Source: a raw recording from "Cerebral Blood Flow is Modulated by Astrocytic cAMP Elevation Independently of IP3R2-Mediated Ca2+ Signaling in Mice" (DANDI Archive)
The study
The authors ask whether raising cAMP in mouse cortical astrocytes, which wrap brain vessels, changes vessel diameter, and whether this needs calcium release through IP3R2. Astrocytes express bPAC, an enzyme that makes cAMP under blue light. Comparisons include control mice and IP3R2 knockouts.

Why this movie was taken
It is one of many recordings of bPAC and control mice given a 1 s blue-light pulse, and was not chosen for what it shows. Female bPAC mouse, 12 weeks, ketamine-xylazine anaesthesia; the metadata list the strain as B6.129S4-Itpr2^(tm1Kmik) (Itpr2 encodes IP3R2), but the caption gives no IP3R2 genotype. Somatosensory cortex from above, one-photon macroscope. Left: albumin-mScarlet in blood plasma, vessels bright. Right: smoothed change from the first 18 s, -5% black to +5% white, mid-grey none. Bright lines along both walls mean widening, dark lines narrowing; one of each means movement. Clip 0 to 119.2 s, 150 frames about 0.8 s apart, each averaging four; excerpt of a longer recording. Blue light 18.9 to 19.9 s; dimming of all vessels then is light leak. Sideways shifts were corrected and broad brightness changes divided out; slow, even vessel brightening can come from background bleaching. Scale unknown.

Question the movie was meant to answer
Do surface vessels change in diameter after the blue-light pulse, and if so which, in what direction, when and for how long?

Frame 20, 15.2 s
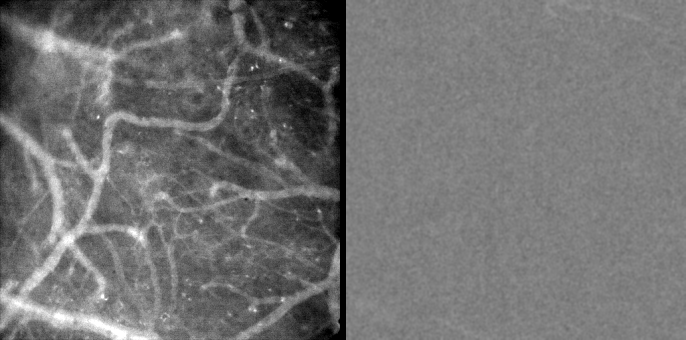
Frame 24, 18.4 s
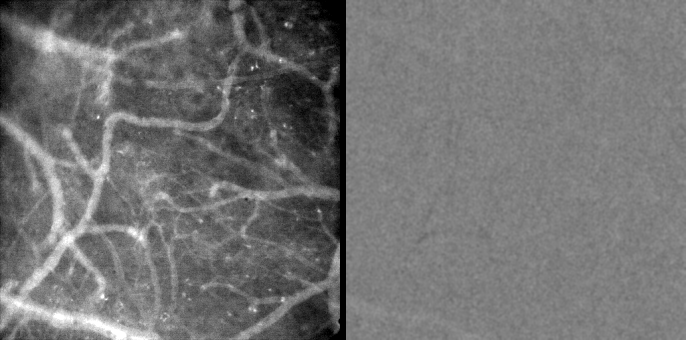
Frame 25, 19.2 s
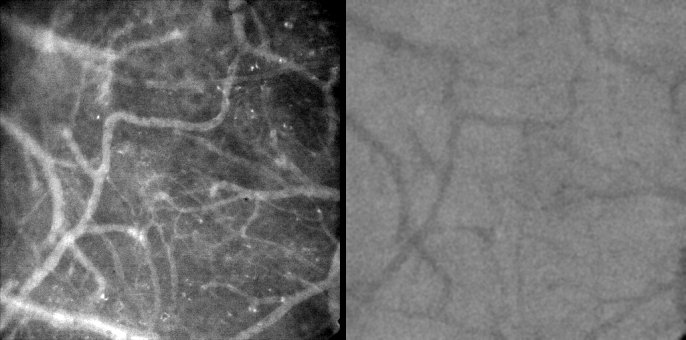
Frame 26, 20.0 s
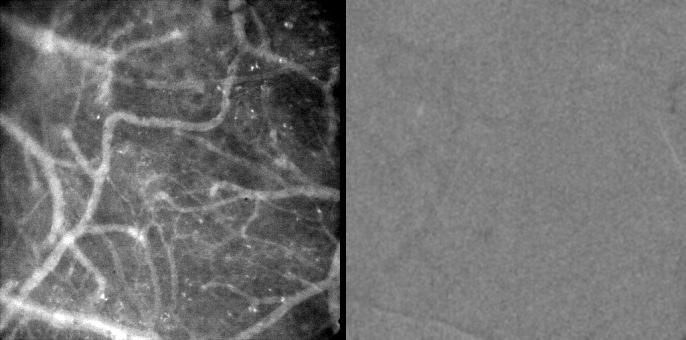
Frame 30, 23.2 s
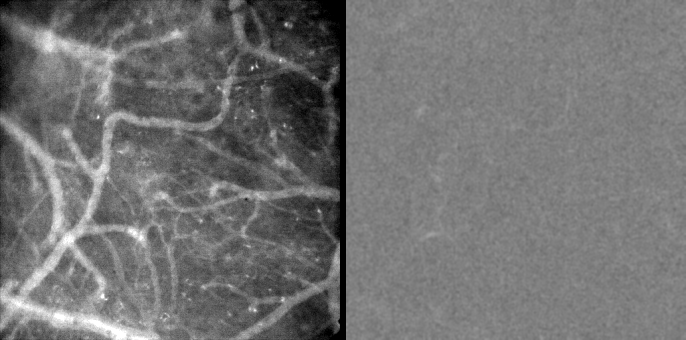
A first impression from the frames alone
A focal pale patch appears with the light pulse, before any wall lines, at the tip of a branch that later widens. Seen: a small pale patch absent in the displayed frames from 13.6 to 18.4 s is present in the light frame at 19.2 s, while vessels around it darken. It is still there at 20.0, 23.2, 27.2 and 30.4 s, and weak at 33.6 s. Pale lines along this branch follow from 36.8 s. The notes do not describe this patch. Because it survives after the leak ends, light leak alone does not explain it. Inference: it could be the first local change in plasma volume, where a vessel dives and astrocyte endfeet are expected. It could also be a small local shift or a light-induced brightness change. It is faint, and its start may precede the pulse in frames not displayed.

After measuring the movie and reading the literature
Tiny vessel spot brightened just before light pulse
In one recording, a small spot on one thin brain-surface vessel really did brighten around the blue-light pulse, but the rise had already begun one to two seconds before the light, so the light probably did not start it; why it brightened is untested.

The site could not be retested: none of the 5 other movies contains it, and flow was not measured. What follows concerns 1 patch in 1 recording.

The first reader saw a pale patch in the light frame near a branch that later widened and asked whether it was the first vascular response to astrocytic cAMP. The patch is real. It lies on a very thin vessel, about 20 px upstream of the bright branch tip, where that vessel is dim at baseline. It steps from 0.00 +/- 0.09% to 0.52-0.79%, 8.9 field SD, and is in both panels. Local shifts are at or below about 0.02 px, there is no equal dark partner, and it outlasts the leak by more than 30 s. The lumen brightens and barely widens, 4.95 to 5.25 px. It stays high to about 55-58 s, then falls to a low residual.

Timing decides the case. In frames 23-24 there is no leak, yet the patch averages 0.20 above baseline; its own baseline never exceeds 0.087 in two frames. The site was located from later frames. Ramp fits put the start at 16.4-17.1 s, and a start after 18.9 s is 20.5 AIC units worse. Of 1,200 rises injected at 18.9 s in quiet sites, none reached the same pre-pulse level. Averaging of raw frames does not explain this, because the leak itself is absent from frame 24. The weak point is that only two frames carry the claim, and frame 23 alone is not beyond baseline excursions.

Order is less clean than it seemed. Most walls and neighbouring stretches brighten from frames 36-66, and stretches on either side of the patch are flat at its first plateau. But the branch-limb junction was also raised before the pulse and strong from about 22 s. That suggests spontaneous vessel change was under way when the light came, which is inference.

Compact brightening steps occur in all 6 movies, controls included: 17 of 247 near the pulse against 14.7 expected. Against this, the main movie alone has 4 of 18, P=0.02, so some light-driven part at later sites is possible.

Best explanation, cause untested: a spontaneous change in plasma or red-cell content, or a small dilation, in one thin vessel. The nearest opened work measured spontaneous arteriole changes with the same label (PMC10487464). The source paper could not be found. The lesson is a caution: check every pre-pulse frame before naming a first responder.

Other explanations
1. First local response to astrocytic cAMP (the reader's idea). For: later wall lines on the connected vessel; 4 of 18 steps near the pulse in this movie. Against: onset in leak-free frames, 0 of 1,200 injected post-pulse rises match; stretches 30-42 and 60-70 px along the same path are flat (0.02, 0.00%) in frames 27-30 while the patch is 0.62%. About 6%.
2. Direct blue-light effect without bPAC. For: light alone raises flow in naive mice (PMC5290324). Against: same pre-pulse onset. About 3%.
3. Leak or display processing. Against: in both panels, outlasts the leak by more than 30 s. About 1%.
4. Tissue shift or focus. Against: local shift at or below about 0.02 px, no equal dark partner. A purely axial shift of this vessel is not excluded. About 4%.
5. Noise. Against: 8.9 field SD, held more than 30 frames. Below 1%.

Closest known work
Nearest opened: PMC10487464 (passages), same albumin-mScarlet label and macroscope through thinned skull. Same: spontaneous arteriole diameter changes, and widening after blue light in opsin mice and controls alike. Differs: awake mice, OptoA1AR, arterioles rather than a focal patch.
PMC12340613 (passages): spontaneous single-capillary stalls in mouse cortex, mostly short. Same: local change without a stimulus. Differs: two-photon red-cell flux and oxygen; no flow measured here, so the link is inference.
PMC4468581 (passages): ChR2 astrocyte light raises flow about 0.7 s after light; differs, onset follows light.
PMC5290324 (passages): blue light raises flow in naive mice; differs, onset follows light.
PMC10495839 (not opened, abstract opening): capillary stall detection.
Left as new: only this one example.

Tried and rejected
Leak carry-over. Motion. Post-pulse onset, including injected rises as a control for the fit. Could processing have made it? Four raw frames are averaged per frame, which could pull an onset earlier by up to one frame (0.8 s), but the leak shows that frame 24 holds no lit raw frame; the change panel is smoothed in space, not time (lag-1 noise correlation 0.01, left panel -0.04). Division by broad brightness would not make a spot of about 68 px. Excerpting hides only what came before 0 s and after 119.2 s, so earlier recurrences cannot be ruled out. Pulse enrichment across movies: none overall; the scan also catches moving vessel edges. Dropped from my first version: the claim that every other vessel change came more than 10 s later.

